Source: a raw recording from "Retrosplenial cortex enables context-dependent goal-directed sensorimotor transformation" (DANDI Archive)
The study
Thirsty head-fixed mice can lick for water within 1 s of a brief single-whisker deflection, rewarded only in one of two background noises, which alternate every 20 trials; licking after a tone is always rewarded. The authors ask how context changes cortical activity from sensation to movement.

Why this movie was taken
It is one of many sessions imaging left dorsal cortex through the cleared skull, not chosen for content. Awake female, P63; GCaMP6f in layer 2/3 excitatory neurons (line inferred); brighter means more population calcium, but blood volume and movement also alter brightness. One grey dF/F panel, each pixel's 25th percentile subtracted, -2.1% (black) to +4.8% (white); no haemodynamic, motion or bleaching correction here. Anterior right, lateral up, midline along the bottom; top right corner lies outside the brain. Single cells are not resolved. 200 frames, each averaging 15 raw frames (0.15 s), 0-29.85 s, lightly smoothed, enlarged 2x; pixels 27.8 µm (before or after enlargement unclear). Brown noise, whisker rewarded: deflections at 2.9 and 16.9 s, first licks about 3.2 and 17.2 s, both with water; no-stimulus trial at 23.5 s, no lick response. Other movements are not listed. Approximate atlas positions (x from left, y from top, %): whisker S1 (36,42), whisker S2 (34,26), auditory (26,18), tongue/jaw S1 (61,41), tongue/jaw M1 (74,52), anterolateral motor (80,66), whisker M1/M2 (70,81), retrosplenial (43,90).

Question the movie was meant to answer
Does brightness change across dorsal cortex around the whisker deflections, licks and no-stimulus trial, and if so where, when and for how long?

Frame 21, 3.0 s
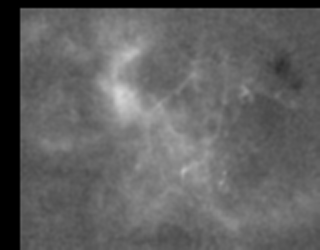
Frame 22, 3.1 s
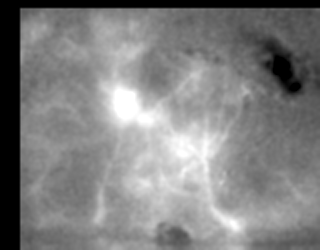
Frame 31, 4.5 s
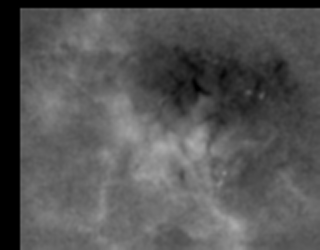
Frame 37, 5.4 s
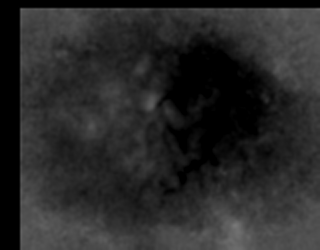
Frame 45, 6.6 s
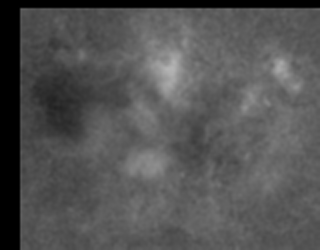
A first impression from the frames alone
Mismatch between calcium and presumed blood-volume response: S1 has the stronger focus, orofacial cortex the much larger dimming. Frames: at 3.1 and 17.1 s whisker S1 exceeds the display range, yet no comparable dark vessel tree centres on it afterwards. Orofacial cortex shows only a modest, partly artefactual rise but the deepest, widest dark tree at 4.8-5.4 and 18.5-19.1 s. Established: hyperaemia often follows local activity within 1-2 s, and superficial calcium does not report all layers. Inference: repeated licking may drive deep layers or inhibitory cells unseen by this indicator, integrate over longer activity, or recruit an arousal or arterial response independent of layer 2/3. Background notes say a calcium-insensitive GFP mouse dims there too, which supports a blood origin but does not explain the mismatch.

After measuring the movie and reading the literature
Blood dimming after licks peaks over mouth cortex
After a whisker-triggered lick this mouse's whisker area lights up most but its mouth-and-jaw area darkens more about two seconds later; across six recordings the mouth area darkened more than the whisker area after 12 of 13 licks, including 3 of 3 in one mouse with a calcium-blind marker, so the darkening is mostly a lick-linked blood change, whose cause was not tested.

The test that would settle coupling, haemoglobin measured beside calcium, cannot be run on these movies. What follows concerns where and when the picture darkens.

When this thirsty mouse feels its whisker flick and licks, whisker cortex brightens most and mouth cortex darkens more. The reader saw this correctly in 2 of 2 trials. Whisker S1 rises 3.8 and 3.5%, against 2.4 and 2.1% in tongue/jaw S1; tongue/jaw S1 then falls to 2.7 and 2.4% below baseline, whisker S1 to 1.6 and 0.9%. A dark vessel tree forms over orofacial cortex, not whisker S1. Clipping makes these underestimates.

Is this a mismatch between nerve activity and blood supply? The darkening is very probably blood. Across six movies tongue/jaw S1 dips more than whisker S1 after 12 of 13 licks, against about half of times away from licks, and none of 2000 time-shifted controls matched this. It holds for 3 of 3 licks in the one calcium-blind GFP mouse. RD048's ratio of whisker to orofacial dip is ordinary; its strong whisker peak stands out. None of four rewarded whisker-lick trials in other movies clearly shows the full mismatch.

I favour two overlapping signals: brief sensory calcium in whisker S1, and a larger blood increase linked to licking or movement near orofacial cortex. A movement marker taken from an image artefact predicts tongue/jaw S1 better than whisker S1 and better than shifted controls. Why blood rises there is untested.

Several measurements go against a simple account. After two short movement bouts whisker S1 falls lower than tongue/jaw S1. After the 13 s bout they are about equal. One GFP lick gives nearly equal wide-disc values at its moment of greatest overall dimming, and GFP dip maps correlate only 0.32 and 0.37 with RD048's. Moving the discs lowers the count to 9 of 13 at worst. Trials without a scored lick are ambiguous, 5 of 5 or 3 of 5 by baseline. Whisker S1 in this clip never shows a strong dark tree although the other five movies do, and after one spontaneous event it darkened far less than an equally bright medial site. Sparse arteries, continuing calcium or real regional coupling could explain that.

Averaging and smoothing cannot make a dip lasting over a second, but one excerpt per session cannot show the session average. Retrieved passages of the source paper analyse earlier windows. The nearest opened paper, PMC12119086, already shows GFP blood signals varying by area; only the orofacial location and licking are added. This is a known confound in a new setting.

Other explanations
Rivals may add; percentages are chances that each contributes.
1. Regional difference in blood response per unit activity (30%). For: pre-stimulus-referenced tjS1 dips are deeper in 5/5 trials without scored licks. Against as a constant bias: away from licks tjS1 is deeper at only 0.49 of times. GFP cannot measure activity.
2. S1 dimming masked by continuing calcium (40%). For: wS1 re-brightens to 2.1% during the second dark tree. Against: vessel contrast is also flat there, and GFP, with nothing to mask, shows the same regional order.
3. Vessel anatomy or window: few visible arteries over this wS1 (40%). For: its vessel contrast is weak throughout this clip but not in 5 of 5 other movies; after the 21.3 s event wS1 and a medial site both reach 4.8%, then fall to -0.3 and -1.6 (one event).
4. Unseen deep-layer or inhibitory activity (15-20%): not testable here.
5. Motion or stray light as cause of the dip (under 10%): it contributes to the rise (GFP tjS1 +1.4 to +1.7, retrosplenial +3.0 to +3.8); the dip outlines vessels and outlasts much of the artefact, although frames 125-128 still carry the artefact.
6. Processing: 15-frame averaging (0.15 s) and 0.8-px smoothing cannot make a dip lasting over 1 s; the percentile subtraction is removed by pre-stimulus referencing; clipping shrinks the effect; bleaching does not recover. The choice of a single 30 s excerpt per session could exaggerate RD048's S1 peak, so the mismatch is not shown for its session average. Uneven background light could scale dF/F by region; not testable.

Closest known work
Nearest: PMC12119086 (opened): GFP widefield and two-photon signals across dorsal cortex, varying with area and depth and not obviously predicted by local calcium. Same principle; it uses V1/ACC and locomotion. Left as new: only the place (orofacial more than whisker S1) and the event (licking).
PMC11792086 (opened): GCaMP plus haemoglobin at rest; coupling differs by region, motor cortex having less HbO influx than sensory. Right method for this question; rest, coarse regions, and its direction does not predict ours.
PMC8285666 (opened): same kind of whisker-to-lick task; tdTomato shows negative signals in visual cortex about 1 s after a visual stimulus. Its orofacial suppression precedes licking, is matched by tjM1 spiking and is a different event.
PMC11209646 (opened): voltage and haemodynamics relate differently to arousal by area; coupling driven by orofacial movement.
PMC8802326 (opened): facial and body motion drives haemodynamics.
PMC4922613 (opened): global haemodynamic component larger than local stimulus response, visual cortex.
PMC9235295 (abstract only): blood flow best predicted by putative inhibitory firing; relevant to rival 4.

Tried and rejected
Pixel correlation of early rise with later dip: inconsistent sign, 0.23 and 0.01 in RD048, -0.68 to +0.68 elsewhere, so brightness does not simply predict the dip; calcium overlap and baseline choice make this weak. Bout length as a graded predictor: longest bouts give tjS1 minima of -2.1 and -1.7, shorter ones -1.5, -0.4 and +0.1 (5 bouts), but the longer-marked 16.9 s bout is not the deepest (-1.7, less clipped), so no dose claim is kept. An absolute marker threshold missed early bout frames; a median-relative one was used. Gain per unit calcium was not estimated: clipped peaks, blood and indicator mixed.

